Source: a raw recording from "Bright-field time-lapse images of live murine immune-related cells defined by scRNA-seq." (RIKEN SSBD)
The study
The depositors filmed single live mouse cells in bright field, then isolated each with an automated cell picker and profiled it by single-cell RNA sequencing, which gave its type. One set covers three cell lines (T cell, leukemia, hematopoietic progenitor); the other covers primary peripheral blood mononuclear cells (CD4+ T, CD8+ T and B cells).

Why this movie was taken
It is one of many recordings in the primary blood set, made to pair label-free images with sequencing-defined types; it was not chosen for any event. It shows one cell typed as CD4+ T. Greyscale transmitted light, one focal plane, Nikon Ti2-E inverted microscope, 20x objective. There is no fluorescent marker: brightness is optical contrast and depends on focus. 30 frames, 1 min apart, 0 to 29 min. The field is a 32 x 32 µm crop, enlarged 4x from 100 x 100 pixels (0.08 µm per pixel as shown), so fine detail is limited. Contrast is fixed; no frames were dropped or averaged. The crop appears to be re-centred on the cell in each frame (inferred), so travel cannot be read. No treatment or control is recorded; medium, temperature and substrate are unknown.

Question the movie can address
What, if anything, changes in the cell's outline, size, internal texture or optical contrast over 29 min?

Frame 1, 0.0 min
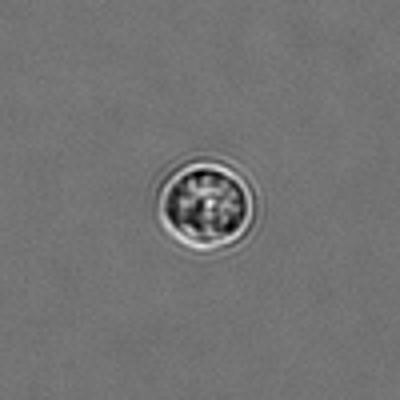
This CD4+ T cell looks like a resting lymphocyte: rounded, unpolarised and about 7–7.6 µm across, close to the roughly 200 µm³ (a sphere of about 7.4 µm) measured for naive human T cells, which triple in volume after activation (PMC10225623). In such cells the nucleus fills most of the volume, leaving a thin rim of cytoplasm with a few mitochondria, the centrosome and little secretory machinery. Beneath the membrane, cortical actin, myosin II and ERM linkers hold the cell round and support short microvilli, which are too fine to see here. In blood, this stiff sphere suits circulation; chemokine, adhesion or antigen signals can remodel the cortex within minutes into a leading edge and trailing uropod.

Here the outline is smooth and slightly oval, about 10% wider than tall, with flattened lower flanks and no lamellipodium, uropod or bleb. The rim is almost evenly bright all round. The interior is coarsely mottled, probably reflecting condensed chromatin clumps in the nucleus with some organelles above or below it, although diffraction in bright field also shapes this pattern and the rim. The sharp, closed edge suggests an intact membrane, but one frame cannot prove viability.

No stimulus is recorded, so the movie tests whether the cell stays quiescent, polarises, or changes volume and texture as a stressed or dying cell might.

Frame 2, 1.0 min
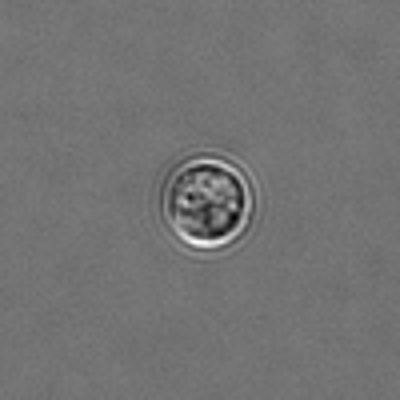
The T cell stays rounded and unpolarised, but its interior looks rearranged within one minute. The central bright spot and the arc above it are gone, replaced by a compact dark spot on one side and a dark branching band through the lower half. Condensed chromatin normally shifts only a fraction of a micrometre in this time, so wholesale reorganisation of the nucleus is unlikely. More probably the whole cell rolled on a weakly adhesive surface, or the nucleus turned inside it, presenting a different face to the focal plane. A small focus change could add to the difference, since the rim is now brighter along one side.

The outline has gone from slightly wide, with flattened lower flanks, to almost circular at about 7 µm. Rolling would hide those flanks; cortical actomyosin tension could also have rounded them out. With no protrusion, bleb or clear size change, nothing here indicates activation, migration or death.

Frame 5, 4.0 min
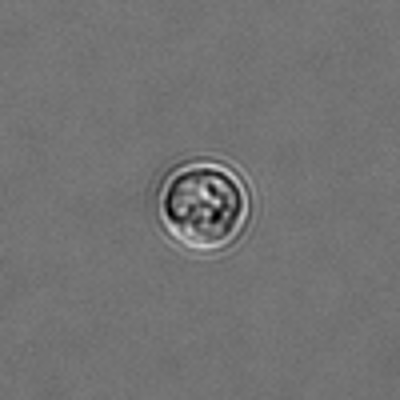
The T cell keeps presenting a new internal pattern each minute inside a nearly unchanged sphere of about 7 µm, which suggests repeated reorientation without any overall change of shape. No dark or bright feature can be followed confidently from one minute to the next, and no simple in-plane turn links the patterns, so out-of-plane tumbling fits best. Thermal rotation alone could turn a free sphere this size by tens of degrees per minute in water, less when close to a surface; firm adhesion would largely prevent it. Tumbling therefore needs no motor activity and does not prove viability, while active nuclear rotation or organelle movement remains possible.

By 4 min, a dark contour follows most of the edge, then turns inward, leaving a paler pocket along the lower side. This may be an off-centre or indented nucleus facing a cytoplasmic pocket, where lymphocytes often keep their centrosome and organelles, but one view cannot establish that. The slight oval at 3 min does not persist, so there is still no sustained polarisation.

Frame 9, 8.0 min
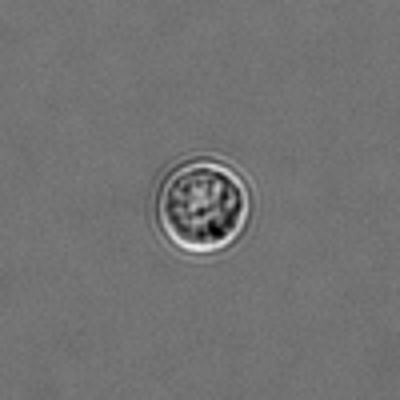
The T cell remains unpolarised, but its shape is labile: at 6 min it becomes clearly oval, about 7.8 by 7.0 µm and its most elongated so far, with a weaker rim at one end, and by 7 min it is nearly circular again. Smaller departures at the start and at 3 min suggest either that the cell is not a perfect sphere and sometimes shows its longer profile, or that the cortex yields and recoils under actomyosin tension. In other work, naive human T cells rounded up within 1–2 min even after being drawn fully into a pipette (PMC10225623), so a recovery this fast is what cortical tension alone could achieve. One-minute sampling cannot separate the two readings, and no bleb or leading edge becomes established.

Between 5 and 6 min the interior is recognisably the same pattern, including a dark arch around a paler centre, turned by only about 15° within the plane. This is direct, though single, evidence that the cell or its nucleus can turn with its contents intact. By 8 min the interior is more finely mottled, with a compact dark patch near the periphery, possibly a chromatin clump or organelle cluster brought into focus. Texture remains across the rest of the cell, giving no sign of apoptotic shrinkage, swelling or activation-driven growth.

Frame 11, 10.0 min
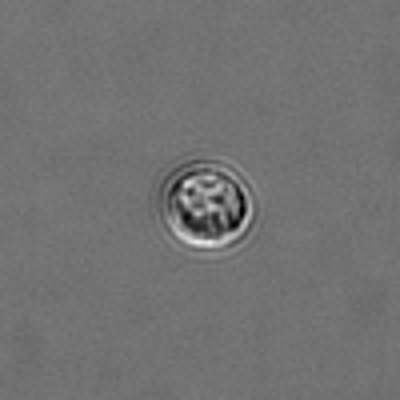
The T cell keeps changing its profile without committing to a polarised shape. At 9 min its outline shows a blunt corner beside a flattened shoulder; by 10 min the corner is gone and the cell is mildly oval, nearly 10% wider than tall. A local angle is harder to explain by an ellipsoid simply turning, so the cell either carries an irregular surface that rolls into profile or its cortex briefly bulges and is pulled back by actomyosin. It never extends into a lamellipodium or separates as a bleb.

The compact peripheral patch of 8 min has left its place by 9 min, but the pattern there resembles that of 8 min after a turn of roughly 70° in the plane, so the cell or its nucleus may have rotated; the match is tentative. By 10 min a thick dark crescent borders a paler, coarsely mottled region and, on one flank, lies inside a second faint contour. This could be an off-centre nucleus with cytoplasm beside it. However, the double contour appears just as the bright rim fades over the upper side, so tilt or focus is at least as likely. The rim stays brightest on the same side while the interior changes, so that asymmetry is probably optical. Projected size shows no convincing loss.

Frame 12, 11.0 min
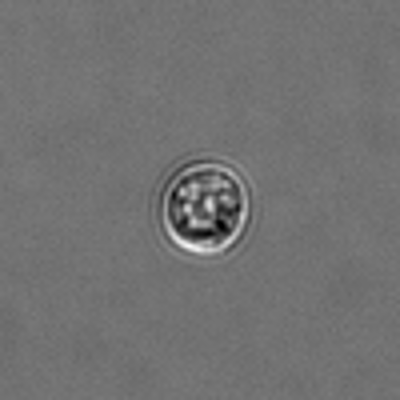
The T cell switches from mildly wide to mildly elongated along the perpendicular direction, about 7.4 by 6.9 µm, with one flank flattened toward its narrower lower end. A tumbling, slightly irregular cell could present its longer profile this way; a brief cortical deformation under actomyosin tension is the alternative. The departure is no larger than earlier transient ovals, and no lamellipodium or uropod forms, so it does not establish polarisation.

Inside, the thick crescent along one flank and the faint second contour are lost, replaced by scattered pale spots above a short dark band. The interior as a whole resembles the 10 min pattern after a turn of about 65–70° in the plane, tentatively another rotation of the cell or nucleus. The dark band, by contrast, stays at the base beside the brightest rim, so it probably does not turn with the contents and may be optical. The second contour's loss weakens its reading as a stable nuclear border. The rim is also more even, so a small focus shift may contribute. Nothing suggests shrinkage or blebbing.

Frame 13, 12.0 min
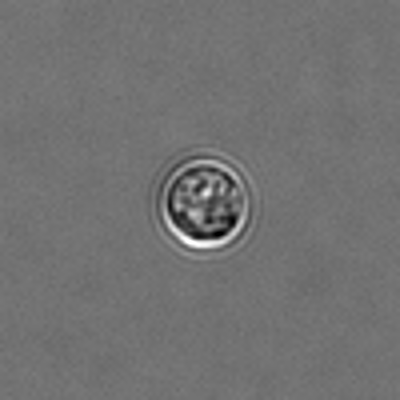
The T cell returns to a nearly circular profile, about 7.1 µm across, within a minute of its mild elongation, so that oval was another transient and not the start of polarisation. The narrowed lower end and flattened flank are gone. Either the irregular cell has rolled its longer axis out of profile, or actomyosin tension has rounded the cortex again; one-minute sampling still cannot separate these.

Inside, the scattered pale spots give way to finer mottling around one bright spot, while a dark band remains low in the cell, now pressed against the rim with a dark patch on one flank. If it is the same nuclear or cytoplasmic region, the cell turned only partly. However, it lies beside the consistently brightest rim, so it may be an edge effect instead, weakening its use as a rotation marker. Stronger surrounding fringes suggest a slight focus change too. No bleb, protrusion or sustained size change appears.

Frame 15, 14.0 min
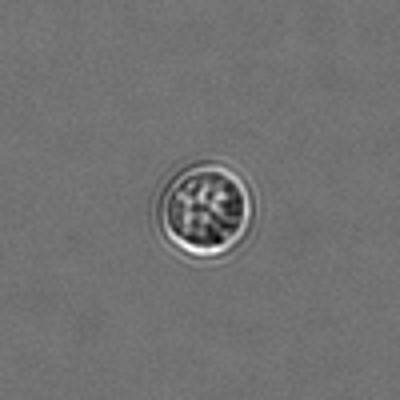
The T cell briefly takes on an angular outline, then rounds up again, still without polarising. At 13 min one lower flank is straight and meets the adjoining side at a blunt corner, much like the corner at 9 min. By 14 min that corner has softened and the cell is about 7 µm across, with a trace of the flattening left on the same flank. If this is the same facet, the cell turned only a little, or the cortex was partway through rounding up under actomyosin tension. Recurring corners fit an irregular, rolling surface at least as well as active bulging.

The mottled interior gives way to oblique dark bands separated by pale strips, possibly chromatin clumps or organelles seen from a new angle, though at this resolution diffraction can draw such stripes. The lower side stays darkest beside the brightest rim while its details change, which favours an optical bias over a persistent nuclear or cytoplasmic region. No bleb, leading edge or sustained size change appears.

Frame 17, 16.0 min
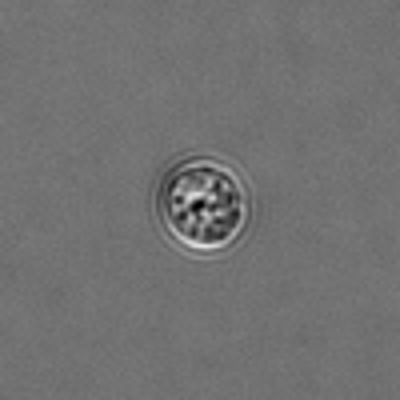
The T cell briefly shows a shallow dent in one flank, then smooths out without polarising. At 15 min the rim bends inward beside a dark internal patch, while the lower flank opposite stays flattened. By 16 min the dent is largely gone and the outline is nearly circular, about 7.2 by 6.9 µm. A fold or facet on a rolling cell could come into profile this way. Local yielding and recovery of the actomyosin cortex is equally possible, and neither a bleb nor a protrusion forms.

Inside, the oblique bands break up, leaving discrete dark spots, one very compact and near the centre, among pale patches. These may be chromatin clumps or organelles brought into view by another turn, but no spot can be matched securely to one a minute earlier. The bright rim and the dark lower zone both weaken by 16 min, supporting the earlier suspicion that they are an optical pair, so focus probably shifted too. The spots could suggest chromatin condensation, but without shrinkage or blebbing they are not evidence of apoptosis.

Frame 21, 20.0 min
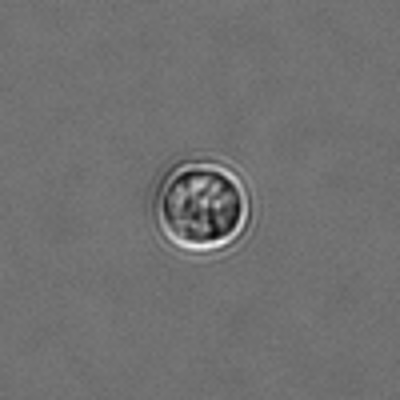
The T cell passes through another brief irregular shape and rounds up again, without polarising. At 17 min one flank swells into a blunt shoulder with a pale margin between the mottled interior and outer contour. By 18 min the flank above it is obliquely flattened and the cell is mildly oval; by 19 min it is round again, and at 20 min nearly circular, about 7.1 µm across. An irregular surface rolling through profile fits, as does a shallow cortical bulge flattened by actomyosin tension; nothing grows into a bleb or lamellipodium.

The compact central spot of 16 min is gone by 17 min, but an equally dark compact spot appears off-centre at 19 min and is gone again at 20 min. Such coming and going weakens progressive chromatin condensation as its explanation. The textures, including a curved dark band at 18 min, cannot be matched between minutes, consistent with continued tumbling. From 17 to 19 min the rim almost vanishes over the upper half, and at 18 and 19 min the projected area reads about 8% low; both recover by 20 min, so this is probably tilt or focus. That recovery argues against shrinkage or swelling.

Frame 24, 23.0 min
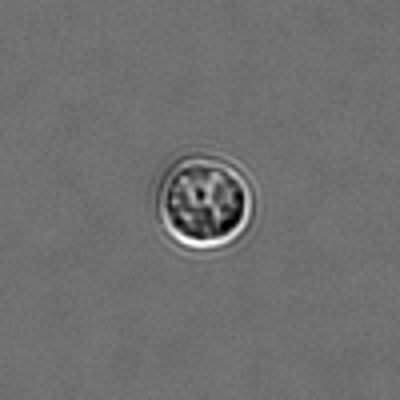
The T cell stays round and unpolarised while its inner view keeps changing, and its small surface irregularities again come and go. At 21 min one lower flank is straight and meets the base at a blunt corner. That facet has softened by 22 min, and by 23 min a slight flattening shows on the upper flank of the same side. An uneven surface rolling through profile fits, as does brief yielding of the actomyosin cortex, and no bleb or leading edge forms.

Inside, several discrete dark spots at 21 min give way to a pale arch, then to one compact dark spot framed by pale branches. Mouse lymphocyte nuclei contain dense chromocentres, so the spots may be these or organelles passing through focus, but none can be matched between minutes. Compact spots like those of 16 and 19 min are present at 21 and 23 min but not at 20 or 22 min, which favours changing views or focus over progressive condensation. Diameter stays about 7.2 µm, so volume appears to be maintained.

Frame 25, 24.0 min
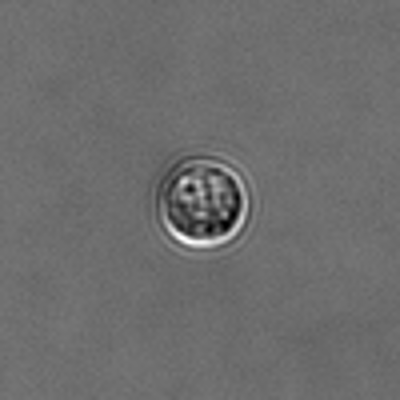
The T cell stays round and unpolarised, with another largely new inner pattern. A compact dark spot again sits in a pale surround, about 0.7 µm farther from the cell's centre than at 23 min. If it were the same chromatin clump or organelle, a turn of roughly 10–20° could carry a feature near the nuclear surface that far, well within thermal rotation. Movement of an organelle or of the nucleus alone would also do. However, the rest of the interior does not share that shift: the pale branches beside the spot have broken into smaller patches, and the two patterns as wholes are no more alike than frames many minutes apart. Compact spots of this kind have appeared in several earlier frames, so two unrelated features in similar places are as likely, and there is no good evidence that the cell turned less over this minute.

The slight flattening of the upper flank is gone, so it was another transient, from rolling or cortical recoil. The outline is almost circular at about 7 µm, and any narrowing is too small to separate from focus. No bleb, protrusion or progressive condensation appears.

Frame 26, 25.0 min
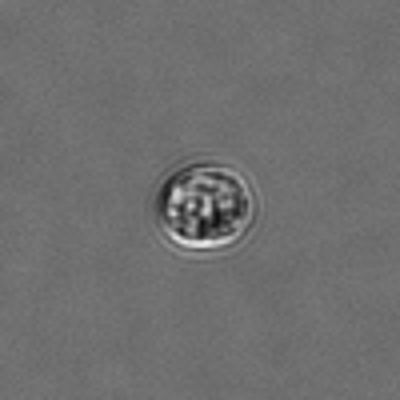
The T cell becomes clearly oval within a minute, about 7.6 by 6.7 µm, its strongest departure from round so far, though only slightly beyond the oval of 6 min. Its projected area is nearly unchanged, so this looks like a change of profile or shape at roughly constant volume, not swelling or shrinkage. An irregular cell rolling its long axis into view could do this. Real cortical deformation, with actomyosin tension becoming uneven, is as good an explanation, because a tense cortex should quickly erase any bump that nothing holds or renews. The ends stay blunt, with no lamellipodium or uropod, so early polarisation is only a guess unless the elongation persists.

The compact spot of 24 min cannot be followed; short dark bars and pale patches replace its surroundings. One upper flank has lost its bright rim and shows a broad dark margin beside pale patches, possibly a tilted or locally uneven surface lying at another focal level. That flank already had one of the weakest rims in many earlier frames, so the optical bias contributes. No discrete bleb separates there.

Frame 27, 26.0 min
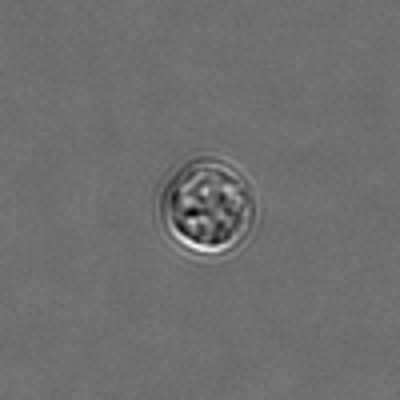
The T cell loses its pronounced oval within a minute and is now almost round, about 7.2 by 6.9 µm and slightly longer across the previous long axis. The elongation was therefore transient, which argues against the early polarisation considered at 25 min. Projected area is again nearly unchanged, so the cell redistributed or re-presented a similar volume. An irregular cell rolling its long axis out of view could do this; an actomyosin cortex that briefly yielded and recoiled remains equally possible.

The upper flank that had lost its bright rim still looks distinctive: it is obliquely flattened, with a pale strip running parallel inside the dark margin. This may be the same facet, with the strip marking a nuclear border beneath thin cytoplasm, although a diffraction fringe could look similar. Elsewhere, the dark bars give way to a compact dark patch among pale spots, with no secure match, consistent with continued turning. No bleb or leading edge forms.

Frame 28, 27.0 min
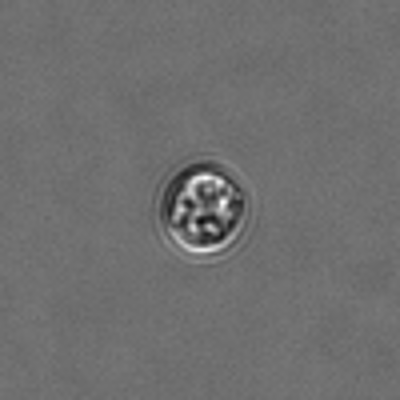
The T cell stays unpolarised but becomes mildly oval again, close to 10% longer than wide, and now looks strongly asymmetric inside. A broad, fairly uniform dark crescent occupies the upper flank, while a pale arch bounds the coarsely textured interior. The dark margin seen there at 25 and 26 min has widened, and the pale strip may have become part of this arch. It could be an off-centre nucleus beside thicker cytoplasm, or a shallow surface bulge lying outside the focal plane. A tilted edge is at least as likely, because the crescent sits on the side where the rim has usually been weakest. A round B cell from the same set, filmed in another well, shows similar crescents on its own weak-rim side, sometimes beside a small protrusion and sometimes with none.

The oblique facet has rounded out, so it was transient. A small ring and a dark arch over two pale spots appear with stronger contrast, possibly chromatin clumps or organelles. Condensation or vacuole formation would need to persist to be credible; no bleb forms. The projected area reads about 9% smaller than a minute earlier, but with the edge this altered that cannot establish volume loss.

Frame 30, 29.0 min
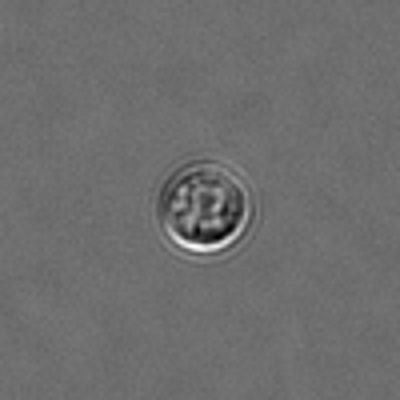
The T cell rounds up again and ends the recording as a smooth, unpolarised sphere about 7.1 µm across, rounder than at the start. The mild oval of 27 min is largely gone by 28 min, so it was another transient, from rolling or cortical recoil under actomyosin tension. The broad crescent thins to a narrow margin at 28 min and becomes a faint double contour by 29 min, which weakens its reading as a stable pocket of cytoplasm. At 28 min the bright rim fades around most of the cell and the projected area still reads low; by 29 min the area is back to its usual value, so the dip was a change of focus or tilt and not lasting shrinkage.

The small ring and arch also vanish within a minute, arguing against lasting vacuoles. A compact dark spot at 28 min is replaced by a pale loop around a grey centre, so progressive chromatin condensation is not supported. Tumbling remains the simplest explanation, though the returning dark lower zone beside the bright rim suggests focus contributes. The rim, almost even at 0 min, is now bright on one side and nearly absent on the other.

Over 29 min, the cell shows no sustained polarisation, blebbing or size change. That fits a quiescent, weakly attached lymphocyte, but it does not prove viability.

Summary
This CD4+ T cell behaves like a resting lymphocyte. In such cells a large nucleus fills most of a small sphere, and cortical actin and myosin keep it round. The cell measures about 7–7.6 µm at the start and about 7.1 µm at 29 min, with no sustained growth, shrinkage, blebbing or polarity. Other T cells of the same set, filmed on other plates, do elongate, and one CD8+ T cell crawls with a leading edge and uropod, so the general conditions do not prevent polarity. The interior pattern is largely replaced from minute to minute. Tumbling on a weakly adhesive surface is the simplest explanation, because thermal rotation could turn a free cell this size by tens of degrees per minute; focus changes add to it. Brief departures from round include corners at 9, 13 and 21 min, a dent at 15 min and ovals at 0, 6, 10, 18, 25 and 27 min. Each relaxes within a minute or two, through rolling of an uneven surface or cortical recoil. Quiescence fits, but viability is unproven.

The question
The movie answers this partly. Outline and size are answered fairly clearly: the cell changes shape slightly and transiently, most at 25 min (about 7.6 by 6.7 µm) and almost as much at 6 min, but is nearly round again a minute later each time. Projected area shows no sustained trend; it reads about 10% low at 18–19 and 27–28 min, when the rim is faint, and recovers, although one focal plane cannot measure volume. Internal texture clearly changes: after one minute the pattern is usually no more alike than frames many minutes apart, even allowing for a turn in the plane. Optical contrast changes too, and this is the one lasting change. The rim is nearly even at 0 min but becomes one-sided, staying bright on one side and losing close to half its contrast on the opposite side after the first 10 min. The background also dims by about 4%. In a B cell of the same set a different side is bright throughout, so illumination, tilt or focus is the probable cause, not polarity of the cell.

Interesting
1. The interior changes faster than the outline. This could mean passive tumbling, or active rotation of the nucleus inside a stationary cell. In this cell a few steps look like turns in the plane, about 15° at 5–6 min and tentatively about 70° at 8–9 and 10–11 min. Another CD4+ cell of the set turns by 15–40° in several minutes with its pattern clearly intact. I favour tumbling, mostly out of the plane, with moderate confidence. Imaging every second with a DNA dye and a sparse surface label would separate them; fixed or ATP-depleted cells should still tumble thermally.

2. The cell becomes oval or angular and recovers within a minute or two. This could reflect fluctuating actomyosin tension or a fixed irregular shape rolling into profile. Naive human T cells round up within 1–2 min after much larger deformation (PMC10225623), so a fixed bump should not last unless the nucleus holds it. A round B cell of the same set also deforms and rounds up within a minute. I lean slightly toward cortical activity. Fast three-dimensional membrane imaging, with blebbistatin or latrunculin compared with vehicle, would test it.

3. Compact dark spots appear at 16, 19, 21, 23, 24, 26 and 28 min and are absent in between. They could be chromocentres, organelles or diffraction effects. The apparent match between 23 and 24 min is not supported by the rest of the pattern, so confidence that any is one object is low. Focal stacks with DNA and mitochondrial dyes would identify them, and a viability dye would check cell health.

